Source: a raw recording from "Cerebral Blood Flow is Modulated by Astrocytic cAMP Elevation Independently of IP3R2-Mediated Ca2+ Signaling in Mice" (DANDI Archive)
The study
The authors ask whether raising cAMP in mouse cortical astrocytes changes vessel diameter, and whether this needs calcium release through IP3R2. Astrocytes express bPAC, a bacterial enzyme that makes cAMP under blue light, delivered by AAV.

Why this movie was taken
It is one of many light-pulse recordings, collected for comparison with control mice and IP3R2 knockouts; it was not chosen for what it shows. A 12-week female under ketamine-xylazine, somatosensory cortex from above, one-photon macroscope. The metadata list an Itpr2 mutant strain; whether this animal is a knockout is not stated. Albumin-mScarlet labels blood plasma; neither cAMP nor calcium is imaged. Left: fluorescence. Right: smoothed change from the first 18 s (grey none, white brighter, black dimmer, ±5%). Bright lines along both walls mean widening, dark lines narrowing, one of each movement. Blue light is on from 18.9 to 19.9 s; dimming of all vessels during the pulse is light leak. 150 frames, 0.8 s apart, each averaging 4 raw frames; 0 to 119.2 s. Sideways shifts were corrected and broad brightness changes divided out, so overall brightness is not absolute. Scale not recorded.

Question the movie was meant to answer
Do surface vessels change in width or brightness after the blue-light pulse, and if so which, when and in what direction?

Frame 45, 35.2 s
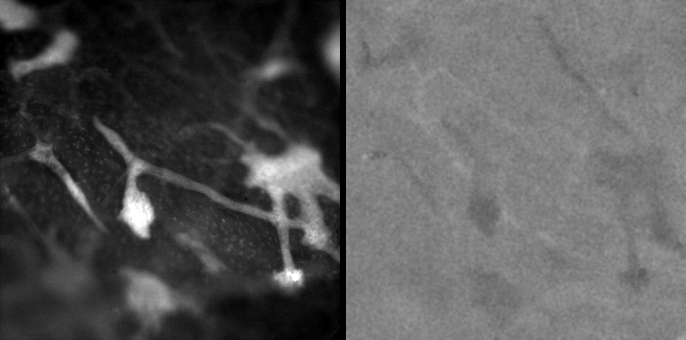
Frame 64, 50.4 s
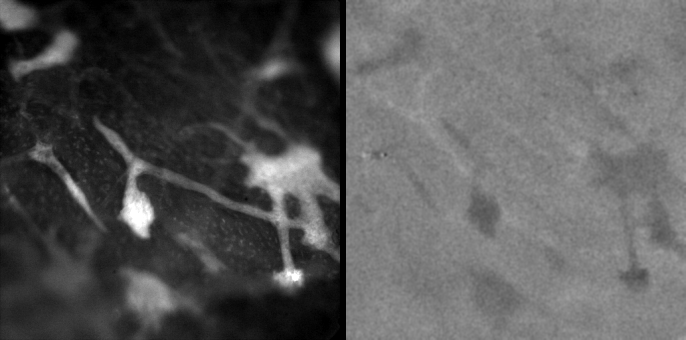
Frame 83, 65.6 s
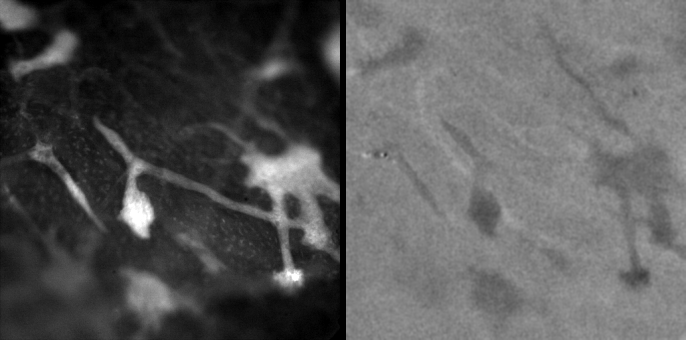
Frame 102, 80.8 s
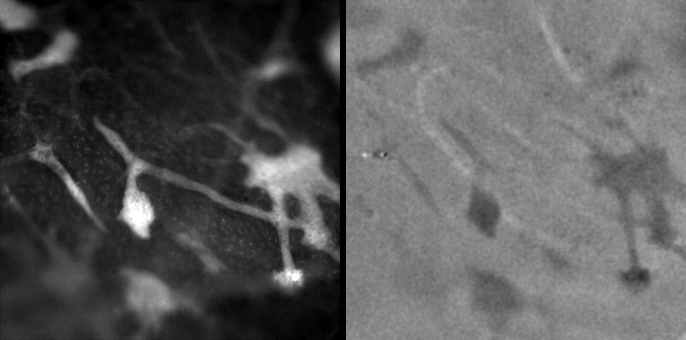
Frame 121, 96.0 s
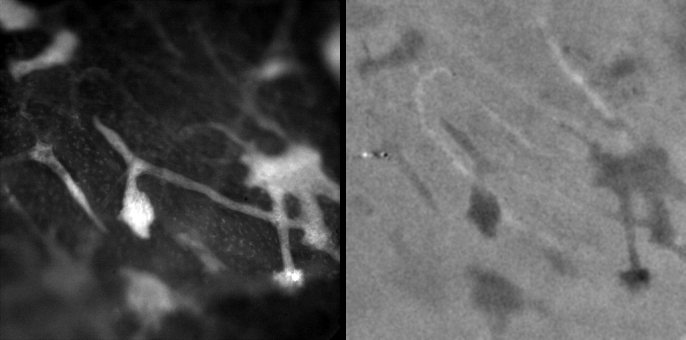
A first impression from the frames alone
Many small vessels repeat the same brief, ordered, opposite-signed episode three times. Seen (frames and earlier notes): near 24.0, 56.0-57.6 and 107.2-108.8 s the slender vessel darkens while the arched vessel brightens. Blurred lower-left patches follow about 1-2 s later. In the last two episodes the left-hand vessel's tip darkens and a dark band crosses the broad region's upper margin. Sharp vessels keep their width and position. Inference: vessels far apart and at different depths share one trigger, such as a breath or gasp, a heart-rate pause or a venous pressure swing under ketamine-xylazine, which briefly re-divides red cells and plasma between branches. The fixed order would then reflect transit delays. The intervals (about 32 and 51 s) are irregular, so simple vasomotion fits poorly. The first episode falls about 4 s after the light and could be mistaken for a response if averaged across trials.

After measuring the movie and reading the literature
Small brain-surface vessels rebalance together, in opposite directions
Three times in two minutes, one set of small vessels seen through an anaesthetised mouse's skull briefly changed brightness together, some dimmer and some brighter, and since five other movies, including two control mice, also show small vessels brightening and dimming in opposition, this is probably ordinary spontaneous rebalancing of blood and not a response to the light.

The cause is untested: breathing, pulse, pressure, flow and haematocrit were not recorded. The claimed fixed order also did not pass its test (p=0.056).

What is seen is one set of small vessels changing brightness together in 3 of 3 reported episodes, near 24, 56 and 107 s: a slender vessel dims while hairpin and arching fine vessels brighten along their whole lumen. With regions drawn from two episodes and read in the third, the hairpin peaks at z of about 8, 8 and 16 and the long arc at 3.5, 9 and 10. Other regions are weaker, especially in the first episode, and only these two exceed 3 every time. Sharp vessels keep their width and position, and motion plus defocus explain at most 1.4% of event-frame variance.

Several measurements trim the original account. A fourth, partial episode at 113-115 s lacks the hairpin. The slender vessel's largest excursion falls outside any episode, and the upper-left vessel joins clearly only in the third. The blurred lower-left patches come last in 3 of 3, but two of those delays are shorter than one frame.

The other movies suggest an ordinary setting. After removing motion, distant vessels are opposed beyond shift surrogates in 6 of 6 movies, including 2 of 2 controls, though weakly in rec_16130150. I found no isolated episode like these in the other five, so the shared process is an inference. The first episode follows the blue light by 4-5 s, but the map returns twice without light, and 5 of 5 other movies are quiet in that window (5th-32nd percentile).

Spontaneous rebalancing of red cells and plasma, or of unresolved lumen volume, fits best. A gasp or heart pause is a live rival. Averaging four frames to 0.8 s blurs the delays. Sampling at 5 Hz could alias a heartbeat, which I could not test. Background division could affect the blurred patches but should not draw vessel-shaped lines. The clip omits 1,000 of 1,600 raw frames, so how rare the episodes are is unknown. My earlier frequency band was partly made by the high-pass filter and is withdrawn.

The nearest paper opened, PMC12340613, reports capillaries gaining flux while others stall; network experiments show similar redistribution (PMC7571285). What remains new is brief wide-field synchrony in one mouse. The source paper could not be found or read.

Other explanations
1. A discrete whole-body event such as a gasp, heart pause or venous pressure swing (about 25%). For: separated, differently focused vessels change within about a frame. Against: partial fourth event without the arch. Nothing physiological was recorded; it would also act through redistribution, so the two are not cleanly separable.
2. Light or cAMP response for the first event (about 4%). For: it starts 4-5 s after light; this movie's activity in frames 29-33 is at its 86th percentile. Against: the map returns twice without light, stronger; in 5 of 5 other movies activity in that window is at the 5th-32nd percentile, so no consistent response.
3. Motion or defocus (about 2%). Against: checks.
4. Processing (about 2%): broad-brightness division could affect the blurred lower-left patches. It should not make vessel-shaped lines; opposition also survives without field-median subtraction.
5. Heartbeat or breathing aliased by 5 Hz sampling (about 2% for the events, higher for the continuous fluctuations elsewhere; exposure and heart rate not recorded, untested).
A local constriction or capillary stall as the initiator is a version of the main explanation. Against: the slender vessel dims at other times without the rest.

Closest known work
Nearest opened: PMC12340613 (passages), two-photon capillary stalls in mouse cortex; some nearby capillaries gain flux, attributed to flow redistributed around the stall. Same: opposite-signed changes in small cortical vessels. Differs: single capillaries and a known stall. Left as new: brief synchrony across a wide field in one mouse.
PMC7571285 (passages): artificial networks; dilating one channel redistributes haematocrit across the network. Differs: in vitro, imposed.
PMC6750893 (passages): simulations with in vivo data; says the particulate nature of blood causes temporal flow fluctuations and that knowledge of them is limited. Differs: time-averaged.
PMC10495839 (passages): most stalls last under 8 s; vessel intensity correlates with diameter, which supports the calibre rival.
PMC10487464 (passages): same plasma label and thinned-skull macroscope, awake; spontaneous arteriole diameter changes. Differs: no small-vessel brightness opposition in passages read.
PMC9606131, PMC12698288 (passages): the label; no synchronised fluctuations in passages read.
PMC12822393 (passages): ketamine-xylazine raises pulsatility and halves heart rate. Differs: cardiac time scale.
Kleinfeld 1998: not opened, seen as a citation only.

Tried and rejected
Motion or defocus: rejected by regression and width tracking. The median R2 in a check failed on blank end frames and is not used.
Fixed order of vessels: tested with leave-one-out masks, not established (p=0.056).
Vasomotion band at 0.07-0.2 Hz: withdrawn, partly made by the high-pass filter.
Anticorrelation as an artefact of median subtraction or vessel walls: retested without subtraction, motion removed, pairs over 40 px apart; survives.
Light-evoked event: no consistent activity after light in 5 of 5 others.
Five-frame template matching: weak detector, event peaks 0.20-0.40 near slow swings of the slender vessel; masked map correlation used instead, which is selected from the events.
Flow direction and calibre versus haematocrit: not resolvable.
Not possible: raw 5 Hz frames, frames outside the clip, breathing, pulse, pressure.

